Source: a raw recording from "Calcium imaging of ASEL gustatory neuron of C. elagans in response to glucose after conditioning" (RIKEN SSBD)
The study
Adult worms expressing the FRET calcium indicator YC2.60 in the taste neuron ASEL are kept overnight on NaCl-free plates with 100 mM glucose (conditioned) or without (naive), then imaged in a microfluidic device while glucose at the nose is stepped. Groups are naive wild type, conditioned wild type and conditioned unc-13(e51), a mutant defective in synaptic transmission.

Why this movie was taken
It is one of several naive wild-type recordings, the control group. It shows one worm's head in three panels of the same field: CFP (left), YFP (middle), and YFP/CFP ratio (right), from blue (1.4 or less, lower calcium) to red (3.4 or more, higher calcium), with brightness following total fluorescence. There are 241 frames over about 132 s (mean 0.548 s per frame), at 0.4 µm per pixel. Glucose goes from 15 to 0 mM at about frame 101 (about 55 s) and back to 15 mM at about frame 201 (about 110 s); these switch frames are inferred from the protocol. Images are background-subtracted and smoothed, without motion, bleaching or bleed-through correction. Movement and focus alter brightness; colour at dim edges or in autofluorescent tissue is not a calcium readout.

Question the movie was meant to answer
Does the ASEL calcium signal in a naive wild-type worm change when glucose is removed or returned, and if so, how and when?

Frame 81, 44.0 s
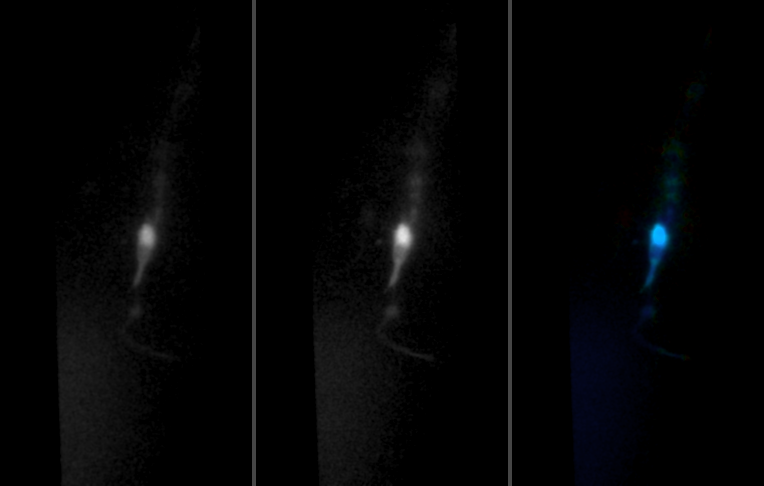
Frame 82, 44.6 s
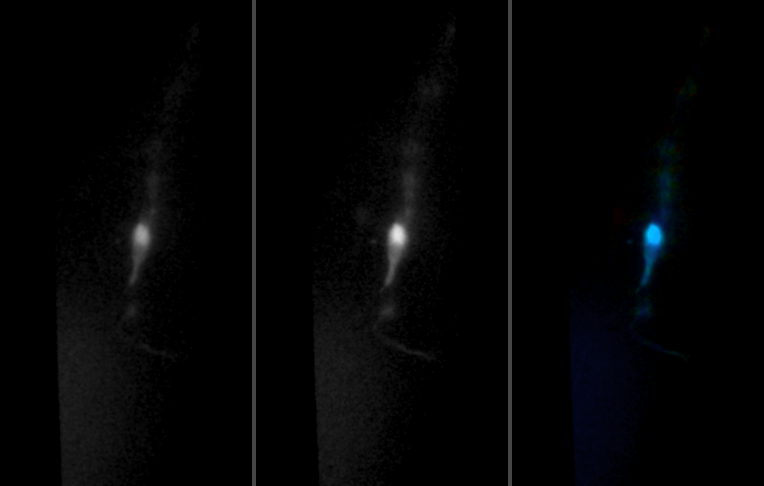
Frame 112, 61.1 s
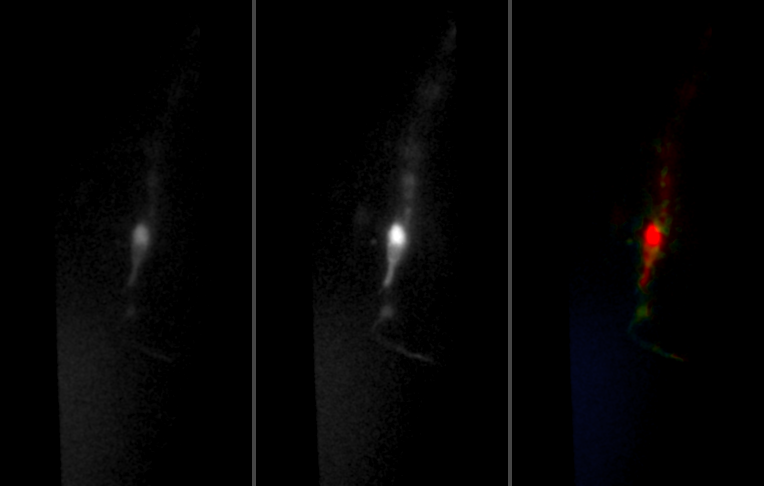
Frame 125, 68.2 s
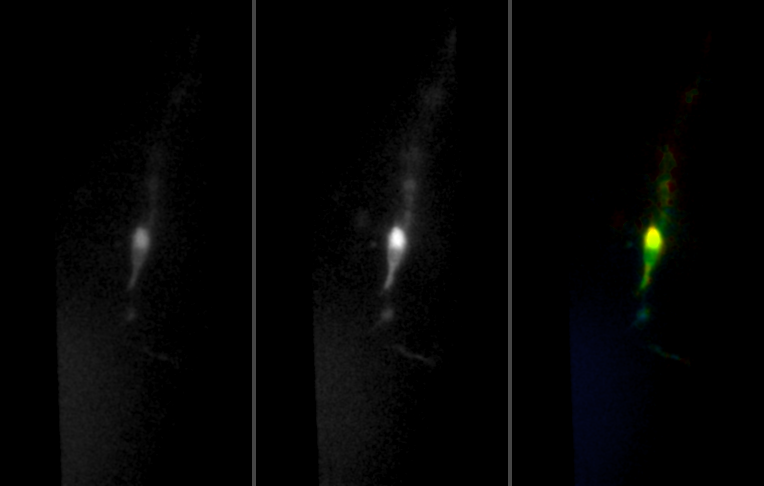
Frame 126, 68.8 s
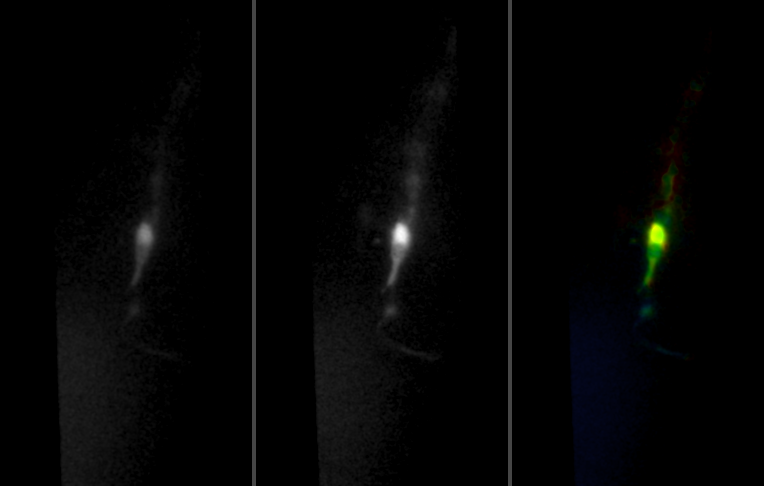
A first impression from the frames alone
Glucose removal excites ASEL, an OFF-type response within about one frame of the inferred switch. Seen: the soma ratio is steady near 1.8 to 55.0 s, is up by about 55.5 s and reaches about 3.5 by 59.4 s. CFP dims and YFP brightens while the head is nearly still, so this is a real FRET gain. Known: ASEL is an ON cell for NaCl, so a rise on removal of a stimulus is the opposite sign. Inference: 15 mM glucose may tonically suppress ASEL, directly or through other neurons, and removal releases it. A fall of about 15 mOsm, if uncompensated, or a flow transient at the switch could also be the stimulus.

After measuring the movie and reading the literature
Removing glucose activates the worm's ASEL taste neuron
When glucose at a worm's nose is switched off, the calcium signal in its left salt-taste neuron (ASEL) jumps within about a second in all six animals measured, a response that the 2023 source paper already reports.

Cause comes first, because its tests are missing: no flow-only switch, solute swap, ASER movie or neuropeptide-release mutant was available. What follows shows a response to the switch; that glucose is the cue rests partly on the source paper.

ASEL is known for responding to rising salt (PMC8429449). Here it is activated when glucose is taken away. The reader's observation is correct. The soma ratio holds at 1.80 +/- 0.02, is 1.82 at frame 101 and 2.09 at frame 102, and peaks at 3.47 at frame 111. CFP falls 34% as YFP rises 25%, as expected of FRET and not of focus or movement. The rise over frames 101-109 is larger than any other window in the recording (0 of 204), and this holds in 6 of 6 animals: four naive, one conditioned, one unc-13. It is small in naive1 and stands on an unsteady baseline in the conditioned animal; naive7 begins to drift up a frame early. Clipped YFP pixels do not make the result: without them the peak is 3.49. These are whole, single-plane movies with simultaneous channels, so projection or excerpting cannot have made the step.

The return of glucose is less tidy. A sharp fall locked to it appears in one of six. The unc-13 signal falls about ten frames before the inferred return, and the naive animals only drift down. In the main movie 12% of the rise is left by then. The cell behaves there like a detector of a decrease that adapts. Release from tonic suppression fits the sign but is untested.

One unc-13 animal responds strongly, matching the paper's n=12, so classical synaptic input is probably not needed. Peptide relay remains live: ASEL responds to benzaldehyde removal largely through AWC (PMC4577979). A flow transient is unlikely because the return switch gives no comparable rise (bump of 0.28 at most, naive4), and the paper reports ASER silent. Buffer adjusted to 350 mOsm with glycerol weakens the osmotic reading, but a glycerol cue is not excluded.

The source paper, PMC10503759, states this response in its abstract and, by caption, plots it in Fig 2C and 2D. The main claim is therefore not new. One leftover: the process below the soma rises ahead of the soma in two of two movies where it can be measured, unmeasurable in four. Small volume alone could explain that, so I do not claim a site of origin.

Conclusion: a real, repeated response and the published result of this experiment. Whether ASEL senses glucose itself is inferred, not shown.

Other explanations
1. Movement, focus or display artefact: <2%. CFP and YFP move in opposite directions in 6 of 6; background flat, no repeated frames; unclipped pixels give the same rise.

2. Spontaneous event: <1%. 6 of 6 have their largest rise at the switch.

3. Flow or pressure transient at the valve: about 8%. Against: no comparable rise at the return switch; the largest bump over f201-206 is 0.28 (naive4), under 0.1 in the other five. The paper's ASER is silent. For: naive4's small bump, and no flow-only control was available. A direction-specific valve effect is not excluded.

4. Osmotic or glycerol cue: about 8%. Paper adjusts to 350 mOsm with glycerol, but the passages read do not state that each buffer was matched separately. If matched, glucose loss coincides with added glycerol; no swap control was found.

5. Relay from another sensory neuron (live, about 30%; overlaps with glucose as the stimulus): ASEL responses to benzaldehyde removal depend largely on AWC (PMC4577979). unc-13 argues only against classical synaptic release; the authors say neuropeptides are not ruled out. Onset within about one frame does not separate the two.

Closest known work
PMC10503759 (opened): the source; same response, same experiment. Nothing in the main claim is left as new.

PMC4577979 (opened): ASEL responds to benzaldehyde removal, slower (5.46 s to maximum) and largely through AWC. Same: OFF-type ASEL response. Differs: odour, secondary.

PMC8429449 (opened): ASEL responds to NaCl increase; opposite sign.

PMC6401061 (not opened; abstract): regenerative ASEL depolarisation; a lead only.

Left over: the process rising before the soma, in few animals, and not searched for in the literature.

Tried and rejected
- Motion, background, repeated frames and saturation as the cause: rejected.
- Projection, averaging or excerpting: single-plane widefield frames, not projections; the whole 241-frame movie was used. CFP and YFP are simultaneous. Gaussian smoothing is spatial, so it cannot make a step in time, but it can blur process into soma. Gamma, 8-bit clipping and background subtraction affect absolute ratios, not the timing. My ratios come from the grey panels, not the coloured panel.
- Signal falls whenever glucose returns: withdrawn as a general statement; sharp and locked in 1 of 6, early in unc-13_10.
- Sustained plateau as evidence against flow: weakened, since unc-13_10's plateau ended before the inferred return.
- Process leads soma as a general feature: 2 of 2 measurable, 4 not measurable, so not claimed.
- Conditioning effect on the late phase: 94% of the rise retained in conditioned WT 8 against 12-69% in four naive. One conditioned animal cannot test it; the paper does with n=13.

